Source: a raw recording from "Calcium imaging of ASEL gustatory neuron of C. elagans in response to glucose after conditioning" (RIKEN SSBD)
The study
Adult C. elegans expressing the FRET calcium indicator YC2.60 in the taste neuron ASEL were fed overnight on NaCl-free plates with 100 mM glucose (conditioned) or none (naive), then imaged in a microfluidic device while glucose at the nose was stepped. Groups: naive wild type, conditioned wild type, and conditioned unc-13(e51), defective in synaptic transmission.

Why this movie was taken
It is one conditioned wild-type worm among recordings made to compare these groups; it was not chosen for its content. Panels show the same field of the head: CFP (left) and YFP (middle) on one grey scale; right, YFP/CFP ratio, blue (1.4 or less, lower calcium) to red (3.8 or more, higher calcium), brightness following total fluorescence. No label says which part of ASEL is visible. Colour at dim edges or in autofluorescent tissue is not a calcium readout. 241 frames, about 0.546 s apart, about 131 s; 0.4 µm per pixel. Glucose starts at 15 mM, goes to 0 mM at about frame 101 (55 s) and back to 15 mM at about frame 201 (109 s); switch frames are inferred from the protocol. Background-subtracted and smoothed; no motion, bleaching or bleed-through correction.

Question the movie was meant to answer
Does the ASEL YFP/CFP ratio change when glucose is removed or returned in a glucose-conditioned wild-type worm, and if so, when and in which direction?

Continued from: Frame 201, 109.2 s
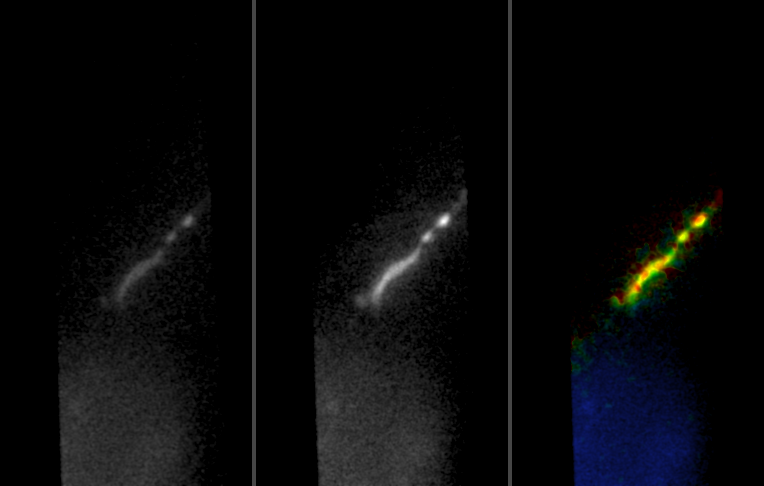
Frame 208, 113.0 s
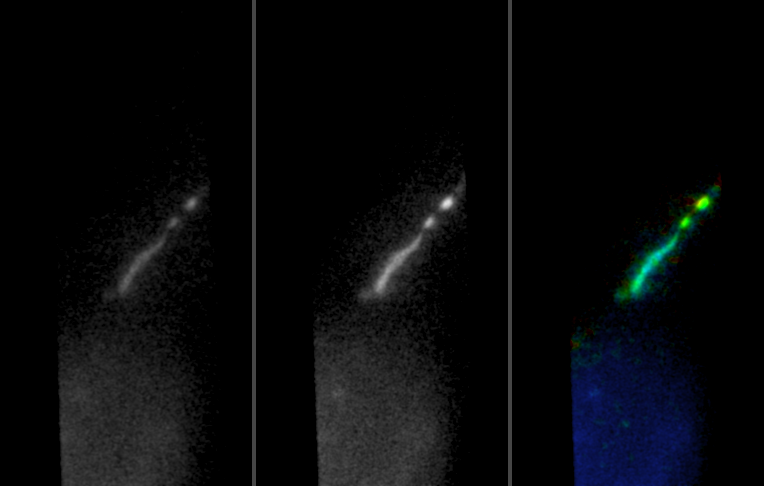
ASEL's calcium falls quickly once glucose returns, reversing the elevation that followed removal. The YFP/CFP ratio first slips in all segments at 109.7-110.3 s, drops clearly along the slender stretch by 110.8-111.3 s and is below mid-scale there by 113.0 s, near its low level before removal. The swellings start down at the same time but fall more slowly, with the brightest still above mid-scale. YFP dims while CFP brightens, the reciprocal change expected for less energy transfer. Neighbouring tissue stays low, and most of the fall precedes the final head shift, so motion is an unlikely main cause.

Calcium entry has probably dropped sharply, perhaps because glucose hyperpolarises ASEL directly or reduces synaptic excitation, while pumps clear calcium, fastest in the stretch that is probably the cell body. Opposite changes at the two switches argue against a simple flow disturbance. A fall within about 3 s also makes slow YC2.60 release unlikely to have sustained the plateau. It is deeper than any dip during the plateau, but whether it lasts is not yet shown, and the inferred switch time limits any latency estimate.

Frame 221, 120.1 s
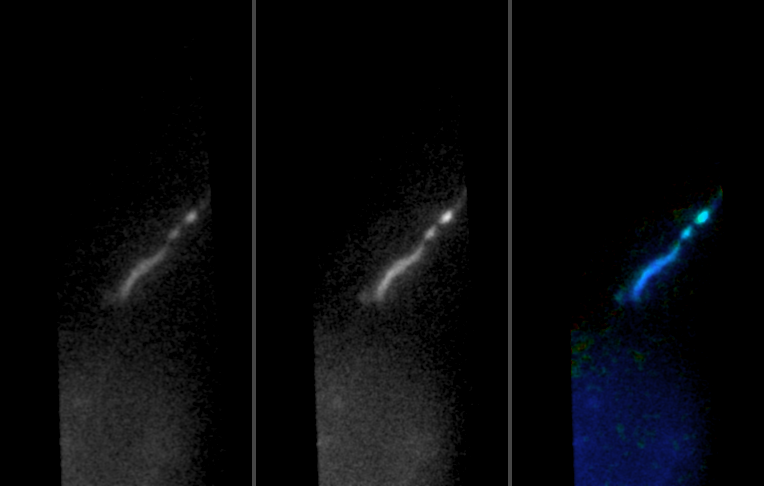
ASEL's calcium keeps falling to about 11 s after the inferred glucose return, so the drop is a lasting, cell-wide response rather than another dip. The slender stretch leads: its YFP/CFP ratio falls along a roughly exponential course with a time constant near 4.5 s, passes its pre-removal level by about 115-116 s and ends low on the scale. The small swelling follows, and the brightest swelling, farthest out along the visible process, is slowest, still near mid-scale at 116.8 s and clearly below it by 119-120 s. CFP brightens by about a quarter or more in stretch and swelling while YFP falls little, as expected for lost energy transfer as the sensor releases calcium. The last swelling drop overlaps a head shift, but most of the decline does not.

Calcium entry probably remains suppressed while extrusion works. The stretch is at least as wide as the swelling, so compartment volume does not explain the order. Stronger extrusion near the cell body, more calcium buffering in the swelling, including by its concentrated sensor, or residual entry in the dendrite are possible. The stretch now lies below both its starting level and its level just before removal, perhaps because returned glucose hyperpolarises ASEL or reduces excitatory input more strongly than steady glucose did. YFP held steady through the long plateau, so bleaching is an unlikely main cause of this undershoot.

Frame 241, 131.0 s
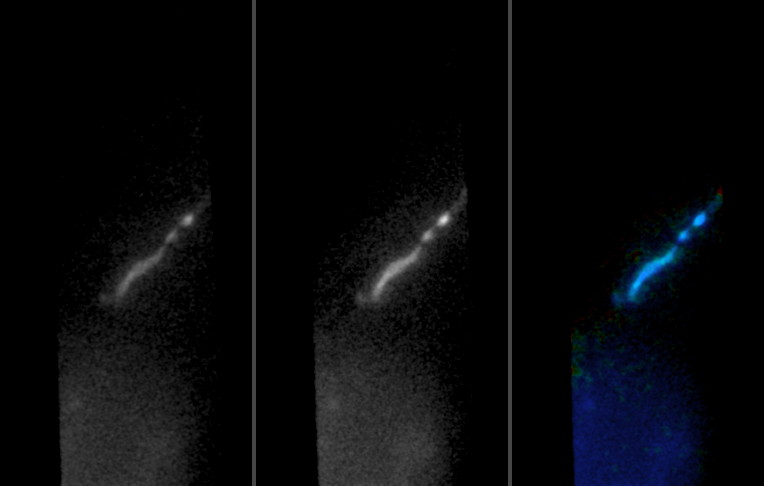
ASEL's calcium stays suppressed to the end of the recording, about 22 s after the inferred glucose return, with a hint of rebound in the last sample. The brightest swelling still reads higher than the slender stretch at 121.7 s, then its YFP/CFP ratio falls by 123.9 s and drifts to its lowest by about 129 s. The stretch stays near 1.6, its lowest level of the recording. At 131.0 s it and the small swelling rise to about 1.8 while the brightest swelling barely changes, leaving them nearly level.

The swelling's late decline fits slower calcium clearance or stronger buffering there while calcium entry stays reduced. The final rise exceeds the small scatter of the preceding frames and could be entry resuming, as in the baseline rebounds, but one sample cannot exclude focus or alignment. The undershoot lies below both the starting level and the level just before removal; it is mainly a gain in CFP along the stretch, as lost energy transfer predicts, and YFP did not fade during the plateau, so bleaching can explain little of it.

In this worm, then, glucose removal raises ASEL calcium for about 54 s and return lowers it. Whether sensory or synaptic drive causes this needs the unc-13 recordings, and whether conditioning matters needs the naive worms.

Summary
ASEL is a salt-sensing neuron with a ciliated dendrite at the nose. YC2.60 reports the balance between its calcium entry, probably partly through voltage-gated channels such as EGL-19 [PMC6401061], and extrusion. The visible parts are probably the drawn-out cell body with the base of the dendrite (the slender stretch) and two dendritic swellings toward the nose. In 15 mM glucose, the YFP/CFP ratio began mid-scale (about 2.5), dipped near 11, 26, 29-30 and 40 s, and settled near 2.0-2.2 from about 48 s. At 54.6-57 s, as glucose was removed, calcium rose steeply throughout the visible cell, peaking near 3.5 in the stretch and 3.75 in the brightest swelling at about 60-66 s. It then relaxed partly, to about 3.2-3.4 by 72 s, and stayed elevated until about 109 s with small swings, so entry probably kept pace with extrusion under maintained depolarisation after partial adaptation. After glucose return every segment began to fall by 109.7 s; the stretch was below mid-scale by 113 s and the brightest swelling clearly so by 119-120 s. The cell ended at about 1.7-1.8, below its starting and pre-removal levels. Glucose may inhibit ASEL directly or act through other neurons; this movie alone cannot separate them.

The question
For this worm, the movie answers clearly that the ratio changes, and in which direction: it rises on glucose removal and falls on return. The rise is first clear at 54.6 s, the inferred switch frame, and has a time constant near 1.5 s; the fall begins at about 109.7 s, within a frame of the inferred return, and takes about 4.5 s (time constant) in the stretch and longer in the swellings. CFP dimmed as YFP rose at removal, and CFP brightened as YFP fell at return, supporting changed energy transfer. Five other recordings of the dataset that were compared (three conditioned, one naive, one unc-13) also jump at frames 101-102, so the inferred removal time is probably right within about a frame. The exact latency still needs a record of the switch at the nose. Display clipping at 3.8 hides some of the swelling's peak. One worm cannot show whether conditioning or synaptic transmission is required.

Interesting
1. ASEL responded to removal and stayed elevated for about 54 s, opposite in sign to its known response to NaCl increases, while relaxing by about a fifth of its rise. It may signal glucose absence tonically. In the one unc-13 recording compared, the rise, the maintained elevation and the fall are all present, which favours a response in ASEL that does not need unc-13-dependent transmission; peptides are not excluded, and unc-13 mutants can have displaced sensory neurons [PMC11641209]. In the one naive worm the rise sagged back within about 20-30 s. I am fairly sure of the elevation, unsure of its cause. Test all worms of each group, longer removals, osmolarity-matched sorbitol and flow-only switches.

2. Baseline and plateau swings partly follow head movement: during the later plateau the ratio is lower when the head is drawn back and higher when it slides forward. This could be focus and CFP-YFP misalignment, or motor-related input to ASEL. The unc-13 worm's baseline is nearly flat despite a large early head displacement, which hints at network input, but it is a single worm. Confidence is low. Test with a calcium-insensitive control sensor and more unc-13 worms.

3. After glucose return the stretch fell fastest, the small swelling more slowly and the brightest swelling slowest, although all started together. Because the stretch is at least as wide as the swelling, compartment thinness does not explain this; uneven extrusion, sensor buffering or residual dendritic entry could. Confidence is moderate: the order is clear, the cause is not. Test with faster confocal imaging and lower sensor expression.

4. Calcium ended below its starting level although glucose was again 15 mM. YFP did not fade during the plateau, so bleaching is an unlikely main cause, and most of the recordings compared, including unc-13, also end below their level before removal. The preceding elevation may leave ASEL hyperpolarised or its extrusion enhanced. Confidence is moderate for the undershoot, low for the cause. Test with no-switch recordings, repeated steps and longer recovery.

